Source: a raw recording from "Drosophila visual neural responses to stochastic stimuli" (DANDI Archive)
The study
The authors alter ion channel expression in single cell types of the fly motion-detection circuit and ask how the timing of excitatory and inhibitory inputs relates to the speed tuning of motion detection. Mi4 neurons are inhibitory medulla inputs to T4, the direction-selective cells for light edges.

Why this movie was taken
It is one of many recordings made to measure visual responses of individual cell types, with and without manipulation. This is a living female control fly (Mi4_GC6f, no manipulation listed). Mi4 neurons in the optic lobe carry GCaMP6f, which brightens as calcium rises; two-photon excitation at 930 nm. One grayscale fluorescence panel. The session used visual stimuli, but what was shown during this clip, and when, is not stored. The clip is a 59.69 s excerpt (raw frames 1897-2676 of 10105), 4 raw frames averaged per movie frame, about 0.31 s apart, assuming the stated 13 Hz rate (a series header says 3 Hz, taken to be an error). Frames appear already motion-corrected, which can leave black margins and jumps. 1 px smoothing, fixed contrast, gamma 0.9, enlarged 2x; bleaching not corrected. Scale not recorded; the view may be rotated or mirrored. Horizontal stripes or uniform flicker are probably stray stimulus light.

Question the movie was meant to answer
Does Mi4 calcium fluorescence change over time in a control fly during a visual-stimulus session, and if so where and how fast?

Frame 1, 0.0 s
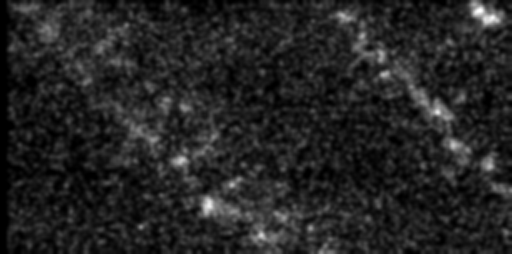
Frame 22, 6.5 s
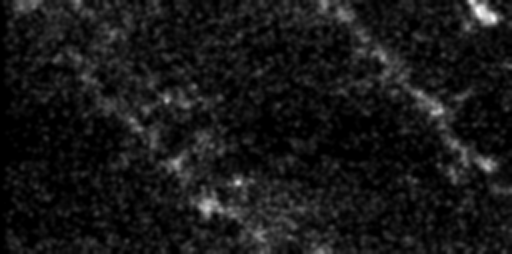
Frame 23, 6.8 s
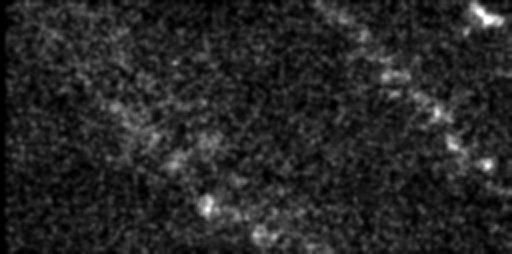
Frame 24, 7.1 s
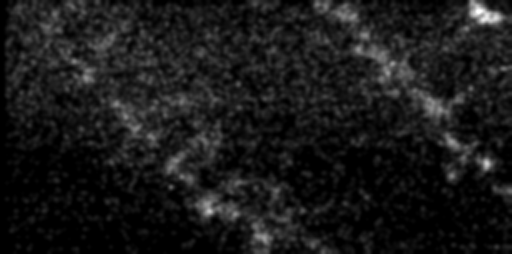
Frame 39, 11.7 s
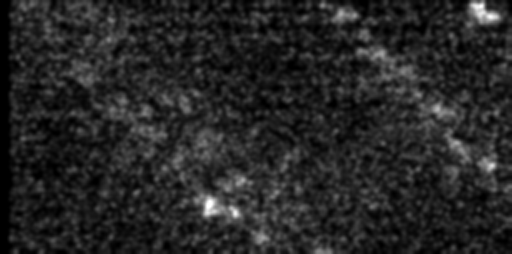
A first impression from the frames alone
Patchy-band Mi4 calcium follows the roughly 10 s light cycle while the narrow band does not. Seen: in all six cycles the main terminal was brighter late in the stripes than late in the following haze, by about 40% on average per the notes, and the farther bead group nearly doubled. The narrow band and the bright structure changed by about 1-2%. Established: one Mi4 cell has both distal and proximal medulla arbors. Inference: calcium may be regulated separately in the two arbors, for example by local entry at output synapses, or different columns may be in focus in each layer. Another clip from this fly had both bands rising in part, so a fixed layer rule is unlikely. Uneven tilt remains an alternative.

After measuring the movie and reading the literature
A few nerve-cell beads follow the light cycle
In one living fly, 3 of 20 spots in one layer of a visual nerve-cell type were clearly brighter at the end of steady-light periods than late in the flickering periods that followed, and 0 of 10 in the other layer were; a second clip of the same fly showed the other layer changing more, so this clip does not show a fixed difference between the two ends of the cell.

Mi4 cells are unicolumnar medulla cells, and the patchy and narrow bands here are presumably two of their layers (inference). Stray light alternates about every 5 s between fine stripes, at about 180 Hz as a steady screen would give, and coarse haze resembling random flicker. Stimulus timing is not stored.

What could not be tested comes first. There is no calcium-insensitive channel, and no cell was traced between the bands. Circular shifts of the trace did not reach significance for the main terminal or farther beads (0.06-0.14), nor for the contrast between bands (0.12). That test is conservative for a periodic signal, but six cycles are few.

Certain beads are nevertheless brighter late in stripes. The main terminal gives 1.37 and two farther beads 1.72 and 1.60, against 1.00 for the narrow band, and onset jitter gives p 0.005 or less for these three. The change is visible by eye. Local backgrounds agree and saturation is slight. The main terminal rises in five cycles of six; in cycle 3 it peaked early. With automatic bead finding, 3 of 20 patchy and 0 of 10 narrow beads exceed 1.2, and the patchy median is only 1.08. So a few foci respond strongly, with a weak rise elsewhere, rather than a whole band. The clip is a single plane; averaging and smoothing treat all beads alike, but it holds only 780 of 10,105 raw frames.

The layer reading is not supported. In the same fly's other clip the narrow band changes more: 4 of 6 narrow beads against 4 of 18 patchy beads exceed 1.2, group ratios 1.31 and 1.04. That counter-evidence has its own weakness, since 15 of 16 badly registered frames fell in haze; they were removed. In 15983359 all 20 beads in both bands rise; 15983406 is nearly flat (1 of 21); the cacophony RNAi movie is mixed (6 up, 5 down of 34). A patchy rise with a flat narrow band appears in 0 of 5 other movies.

In this clip the main terminal shares its time course with its neighbour (0.95), less with the farther beads (0.42) and little with four narrow beads (0.26 or less). The simplest account is that a few Mi4 cells change and the plane cuts different cells in each layer. That is inferred; focus, chance timing and true arbor differences remain possible.

The source paper could not be read. The nearest opened paper reports larger flash responses in one medulla layer of C2 and C3 (PMC13211874). What is left as new is a small, bead-level Mi4 difference. Phase-averaging all raw frames and following single labelled cells would decide it.

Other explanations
1. Separate calcium control in the two arbors of one cell (8%). For: narrow band flat within 4%; patchy/narrow contrast above 1 in 6 of 6 cycles. Against: the same fly's other clip has the opposite weighting, and 15983359 shows both bands rising; 17 of 20 patchy beads stay at or below 1.2. Needed test, tracing one cell through both bands, cannot be run; the seed map found no convincing partner.

2. Slow fluctuations that matched the phase by chance (17%). For: circular shift 0.06-0.14, main-terminal peaks 1-10 frames before haze, surrogates 0.11-0.23. Against: jitter tests, two weakly correlated bead groups agree, clear locking in 15983359.

3. Focus change or uneven tilt (8%). For: no inert marker or z data; in 15983307, 15 of 16 bad frames fell in haze, and image match stayed lower in haze, which also weakens that clip as counter-evidence. Against here: left-band shift differs by about 0.45 enlarged px or less between phases, image match 0.857 vs 0.865, no badly matched frames.

4. Background, saturation or display (2%). Against: local backgrounds agree; 1.3% of main-terminal pixels saturated, which would shrink the effect.

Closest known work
Nearest opened: PMC13211874 (excerpts), GCaMP6f in the GABAergic columnar cells C2 and C3; flash responses in layer M1 larger than in other medulla layers, similar kinetics. Same: response size differs between layers of a columnar cell type. Different: other cell types, known flashes, pooled cells. Left as new: only that Mi4 beads in an archived control clip differ in a slow phase-linked change, seen in 3 of 20 patchy and 0 of 10 narrow beads; no new mechanism.

PMC8371135 (opened, excerpts): Mi4 as an inhibitory T4 input; cites compartmentalisation of CT1. No Mi4 imaging by layer in the passages read.

PMC5435463 (opened, excerpts): Mi4 is unicolumnar and inputs T4 in M10. Anatomy only.

PMC7485980 (opened, excerpts): calcium in L2 terminals in M2; no Mi4 arbor comparison seen.

PMC5606228 and PMC7003801 (recalled leads): not in the collection, unread.

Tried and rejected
Lagged correlation of bead signals with frame-averaged stray light, all frames: at most about 0.18 in size, no usable filter at 0.31 s sampling. Slightly different windows gave a main-terminal ratio of 1.31, so "about 40%" depends somewhat on the window. Fixed-period windows gave surrogate p 0.19 for the main terminal. In 15983307 single patchy beads also rose (4 of 18 above 1.2), so "narrow only" was rejected there too. In 15982576 opposite signs between beads and between cycles were not averaged into a repeat. Movie 15982858 was not used: seven broad dark intervals, then none. Projection and averaging: one plane, so no projection; averaging four frames and 1 px smoothing act equally on all beads and phases and could not make a bead-specific 10 s change, but the excerpt is 780 of 10,105 raw frames, so six cycles may be unrepresentative. Stored motion correction could add phase-linked error, as seen in 15983307.

